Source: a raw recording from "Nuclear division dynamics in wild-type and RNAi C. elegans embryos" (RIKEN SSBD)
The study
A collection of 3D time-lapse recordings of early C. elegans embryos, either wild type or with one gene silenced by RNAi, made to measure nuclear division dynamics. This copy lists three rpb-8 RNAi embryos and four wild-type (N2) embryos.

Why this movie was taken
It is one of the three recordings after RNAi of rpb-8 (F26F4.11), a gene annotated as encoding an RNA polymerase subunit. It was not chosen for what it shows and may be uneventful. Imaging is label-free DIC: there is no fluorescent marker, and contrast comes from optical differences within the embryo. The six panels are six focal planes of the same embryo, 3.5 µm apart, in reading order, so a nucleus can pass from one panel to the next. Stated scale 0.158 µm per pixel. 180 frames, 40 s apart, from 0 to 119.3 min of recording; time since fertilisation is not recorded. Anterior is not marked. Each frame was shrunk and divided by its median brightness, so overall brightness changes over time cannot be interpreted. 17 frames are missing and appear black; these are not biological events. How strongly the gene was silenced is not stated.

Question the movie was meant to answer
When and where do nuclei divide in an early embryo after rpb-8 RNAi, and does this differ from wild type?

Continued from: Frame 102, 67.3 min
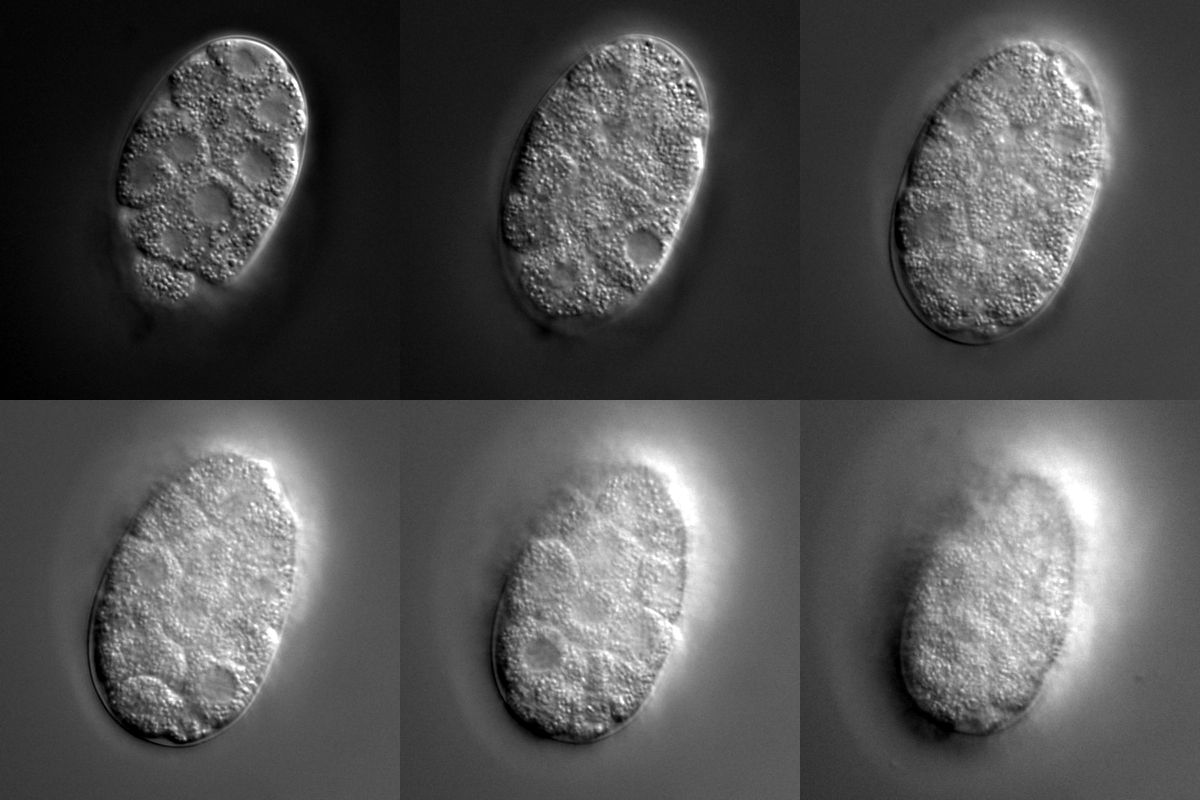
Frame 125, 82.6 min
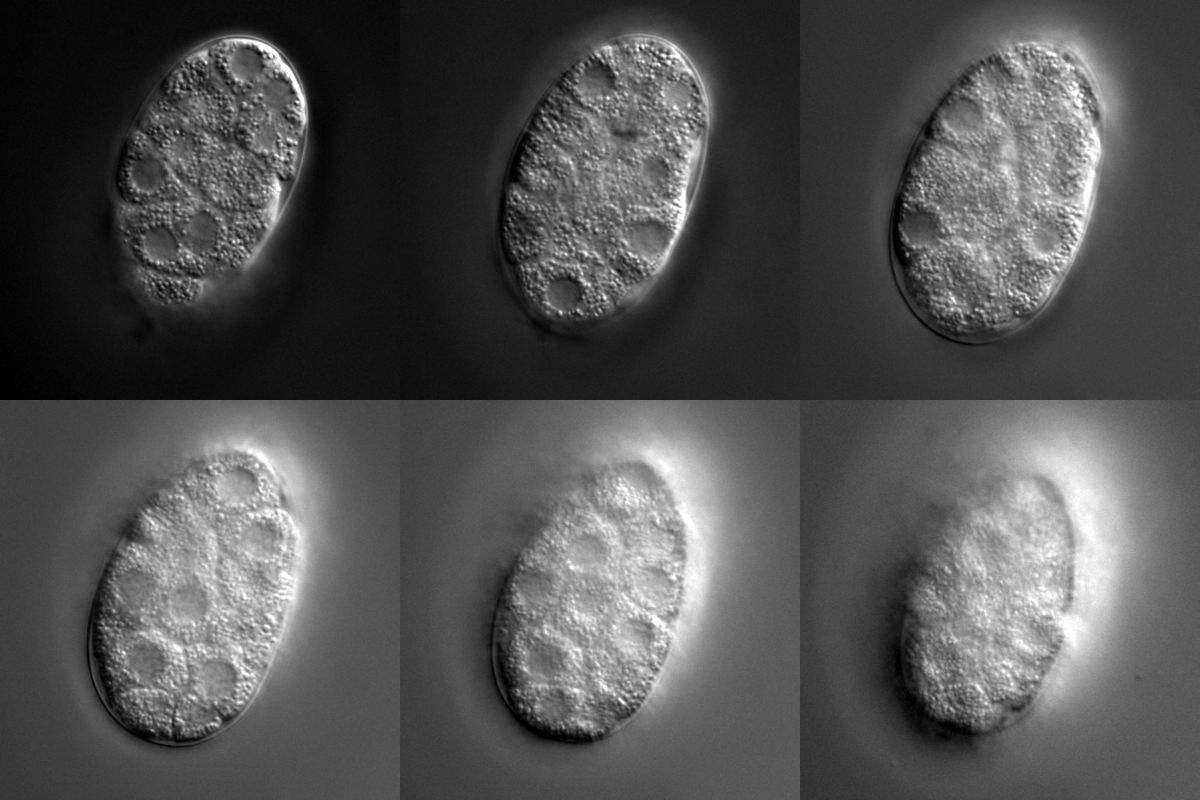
P3 and then both MS daughters divide while the 16 probable AB cells rest in a longer interphase and the gut precursors keep pausing. P3's clear zone was still present at 66.0 min, and by 68.0 min a cleft at the posterior pole separates a larger dorsal cell, presumably D, from a smaller one beside Ep, presumably P4. D's nucleus had re-formed by about 70 min. P3 therefore cycled in about 27-28 min, again last and again unequal, and kept the germline cell beside the gut lineage.

The two MS nuclei, side by side in the first plane, persist until about 80.0 min and are both replaced by granular cytoplasm by 81.3 min, about 24-25 min after birth. In wild type MSa and MSp cycle in about 22-24 min, while Ea and Ep take about 40-42 min (PMC4152275). AB nuclei, small and soft at 67.3 min, are now large and bounded, with no synchronous breakdown.

Probable Ea and Ep still have bounded nuclei about 25 min after birth, so E has parted from MS in timing as it should. Embryos unable to make intestine tend to divide these cells early (PMC4152275). But Ea's nucleus has stayed about 5 µm and Ep's about 7-8 µm from the embryo outline since their AB neighbours divided, so neither has moved clearly inward. At the probable 26-cell stage or beyond, wild-type gut precursors are expected to be ingressing.

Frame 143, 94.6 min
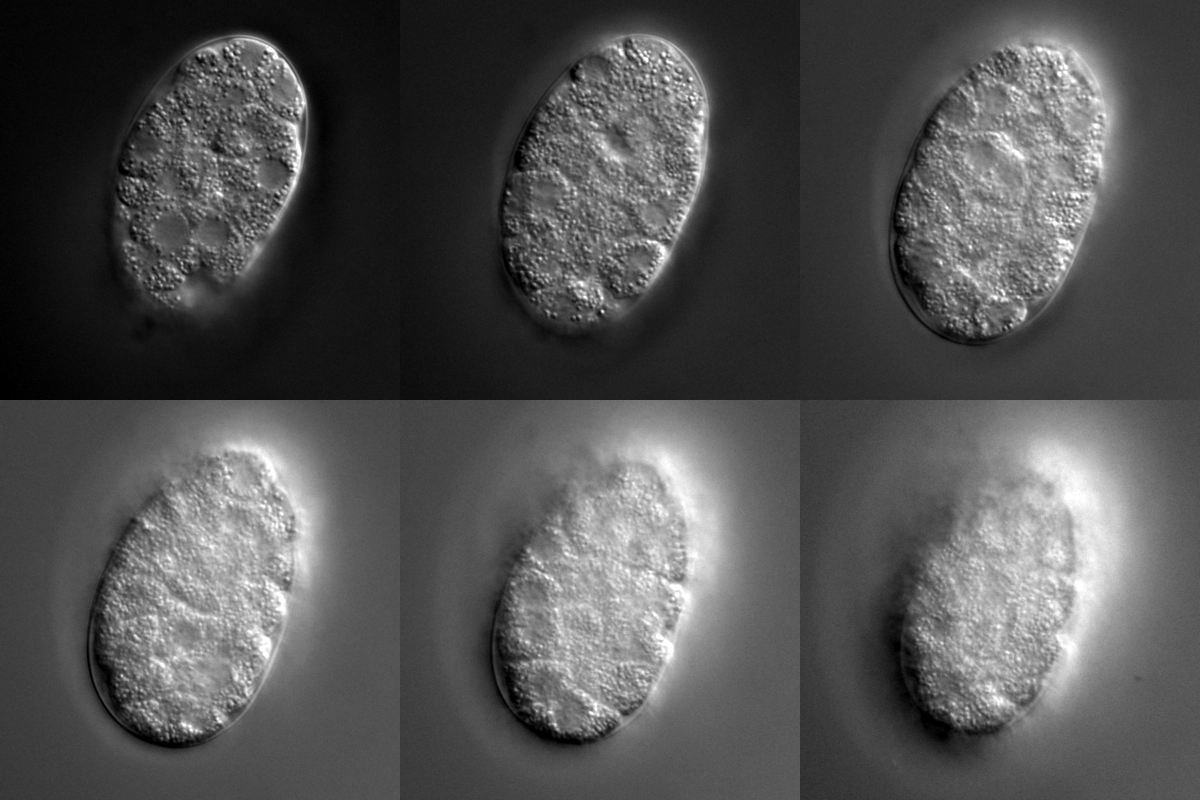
The 16-cell AB lineage enters its next mitotic round, and probable Ea divides with it at the ventral surface instead of ingressing first. Bounded AB nuclei persist at 86.6 min, thin out over about 88-91 min and are largely gone from the middle and deeper planes by 92.6 min, presumably through envelope breakdown. Small clefts and rounded cells along the flanks fit cytokinesis. This round comes about 27 min after the last, within the 25-28 min of three wild-type recordings from the same set, so AB shows no clear slowing after rpb-8 RNAi.

Ea's large nucleus softened from about 90 min. A granule-poor zone still occupied its place at 91.3 min, but by 92.6 min a granular band and a boundary split it into two cells along the ventral flank, about 35 min after E divided. Each then has its own clear area, still about 5-6 µm from the outline. Probable Ep keeps a clear zone near the posterior-ventral surface at 94.6 min.

In the wild-type recordings, nuclei identified as probable gut precursors by their long interphase moved inward from about 7-9 to 11-14 µm from the outline. Failure to ingress before dividing fits impaired gut-gene transcription, as in mutants that cannot make intestine (PMC4152275), but the movie reports neither transcription nor fate.

Two paired nuclei in the first plane stayed bounded since about 82 min; one is probably an MS daughter still in interphase. A curved boundary surrounds a smooth deep region in the third plane; its identity is unresolved.

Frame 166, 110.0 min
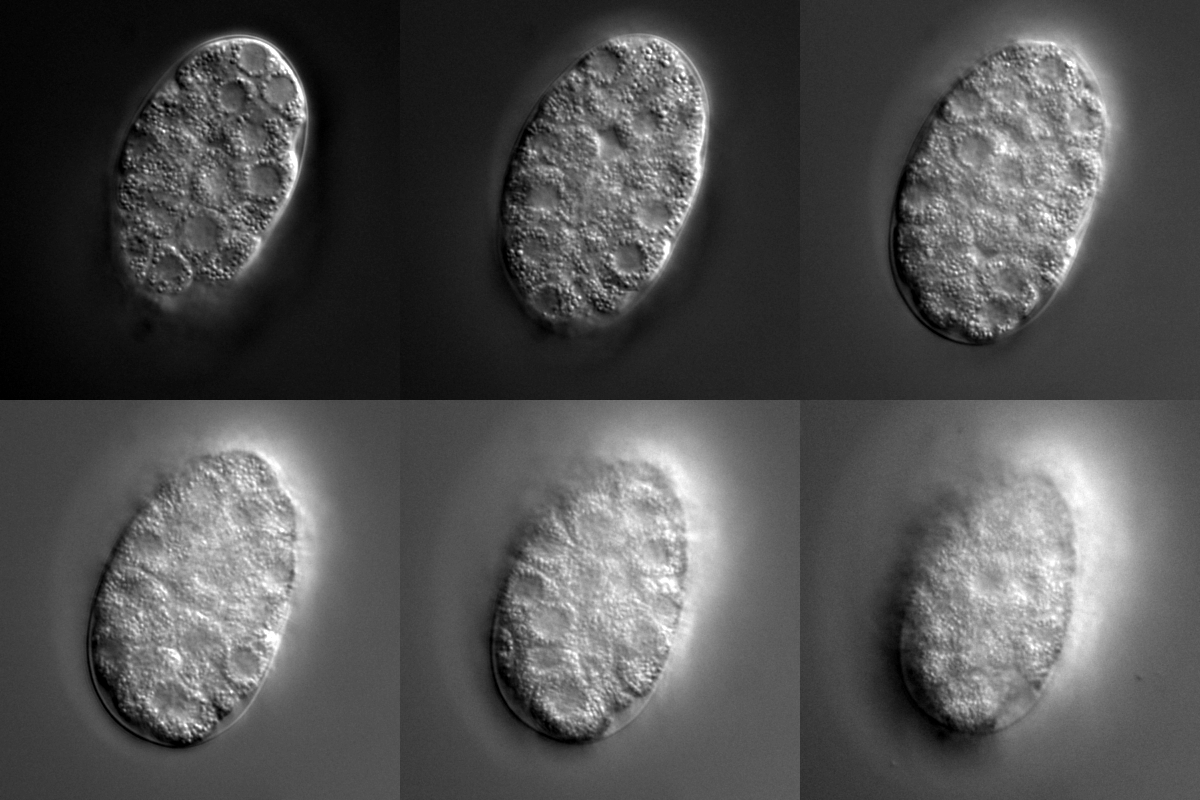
The embryo has finished its last broad mitotic round and returned to interphase, with probable gut cells still on the surface. Probable Ep lost its clear zone between about 95 and 97 min, presumably dividing about 38-39 min after birth and a few minutes after Ea. Its daughters cannot be followed. The two probable Ea daughters rebuild nuclei and remain at the ventral flank in the second plane at 110.0 min, so this part of the E lineage has not been internalised. In wild type Ea and Ep ingress before they divide, so this points to failed or delayed gastrulation, provided the lineage assignment is right.

Elsewhere, nuclei sparse at 94.6 min reappear along the flanks and posterior by about 97-100 min and are bounded across most planes by 102.6-110 min. They are more numerous and generally smaller, as expected when divisions partition a nearly fixed volume. If all 16 AB cells divided, AB now contributes 32, though the nuclei cannot be fully counted. Re-formed envelopes show that chromosome segregation and nuclear assembly still work widely after rpb-8 RNAi.

A large posterior cell, probably D, enlarges in the fourth and fifth planes and keeps a big nucleus at 110.0 min, consistent with a slow P-lineage cycle. The deep curved boundary in the third plane loses its earlier form, favouring a reshaping or dividing cell over a stable internal compartment. Widespread interphase at about 15 min is no evidence of arrest, because AB cycles were already lengthening.

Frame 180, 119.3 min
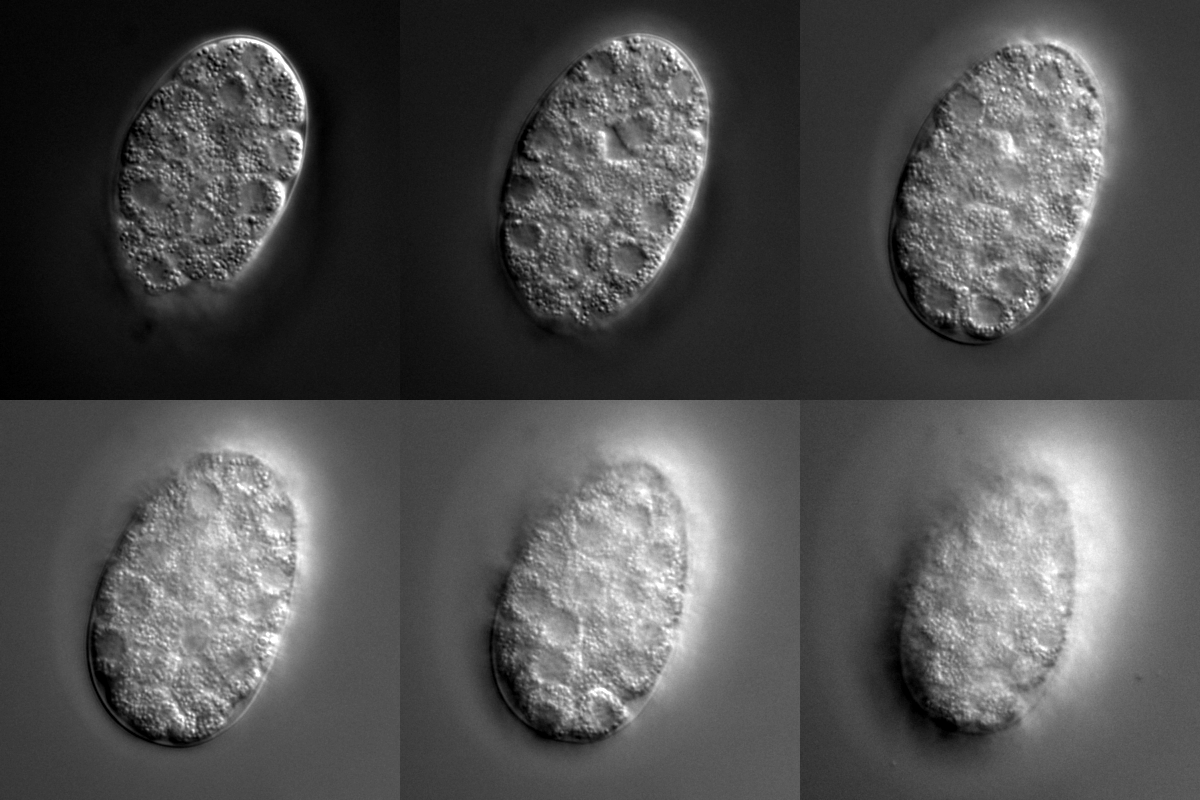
The embryo stays mostly in interphase as a few cells divide locally, so no synchronous AB round begins before recording ends. Bounded nuclei persist along both flanks at 119.3 min, about 26 min after the last broad round. AB cycles lengthen in wild type too, so this is not evidence of arrest.

At the posterior pole the large nucleus of probable D gives way to a diffuse clear zone by about 114.6 min, and by 116.7 min two rounded cells lie side by side there in the fifth plane. This is probably D's division, nearly 50 min after P3 divided, though crowding leaves the identity uncertain. Two cells along one flank of the first plane also bulge more distinctly, through rounding or repacking.

Inside the second plane, a smooth, angular area enlarges between cells. It is probably a small blastocoel-like space, but no cell clearly ingresses into it.

Overall, rpb-8 RNAi causes no early division block here, and the AB rounds keep wild-type tempo. The clearest departure is in the gut lineage, whose probable precursors divided without first moving inside. That fits a greater need for new transcription in gastrulation than in cleavage, although knockdown strength and gut-gene expression were not recorded.

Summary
The embryo divides by maternally supplied machinery, while inherited polarity and cell contacts set each lineage's timing and spindle direction. The zygote, probably already in mitosis at 0 min, started cleaving by 3.3 min into a larger AB and smaller P1. AB led, furrowing at 18.0 min. P1 followed by 20.7 min, giving a normal-looking four-cell diamond with ABp touching P2. ABa and ABp cleaved together at about 32 min, with deeper sisters further forward, then EMS at 36.7 and P2 near 40 min. Later AB rounds came at about 48, 65 and 93 min. MS and E divided at about 56-57 min, C near 60.6 min, P3 near 68 min and both MS daughters near 81 min. Probable Ea divided at about 92 min and Ep near 96 min, without first moving inside. Between rounds, nuclei re-formed and enlarged, probably through import and DNA replication. Many small cells, mainly in interphase, filled the embryo at 119.3 min.

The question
The movie answers when and where the early nuclei divide: AB before P1, AB daughters before EMS and P2, MS and E before C, and P3 last at about 68 min. AB intervals were about 14.7, 14, 16-17, 17 and 27 min. Three wild-type recordings of the same set, timed in the same way, gave 13.3-14.7, 13.3-14.7, 15.3, 16.7-18 and 25-28 min. The AB lineage therefore shows no clear slowing, and no division block appears. The difference found is in the gut lineage, in position and perhaps slightly in timing. This is one RNAi embryo; the other two rpb-8 recordings were not lineaged, and temperature and knockdown strength are not given. Frames 40 s apart, some missing, limit precision. After about 95 min crowding hides most identities.

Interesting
1. Probable Ea stayed about 5-7 µm and Ep about 7-9 µm from the embryo outline for over 30 min, and Ea then divided at the ventral surface. In three wild-type recordings, one or two probable gut precursors moved inward, from about 7-9 to 11-14 µm. Gut ingression therefore probably failed or was delayed, as expected if rpb-8 RNAi weakened zygotic transcription. Confidence is moderate that they did not ingress, and low for the cause, because wild-type cells were identified by their long interphase. Membrane and end-1 reporters in all three RNAi embryos would test it.

2. Ea and Ep cycled in about 35 and 38-39 min, against 24-25 min for the MS daughters. Wild type takes about 40-42 and 22-24 min (PMC4152275), so the pause survived but may be slightly short, perhaps because new transcription was only partly lost. Confidence is low, since temperature is unknown. Lineaging more embryos alongside wild type, with wee-1.1 RNA measured in E, would test it.

3. A smooth, angular space lay between cells inside the second plane at 119.3 min. It may be a blastocoel left unfilled because gut cells stayed outside, or a normal gap. Confidence is moderate that it is a space and low that it is abnormal. Membrane-labelled volumes of stage-matched wild-type and RNAi embryos would compare its size and fate.

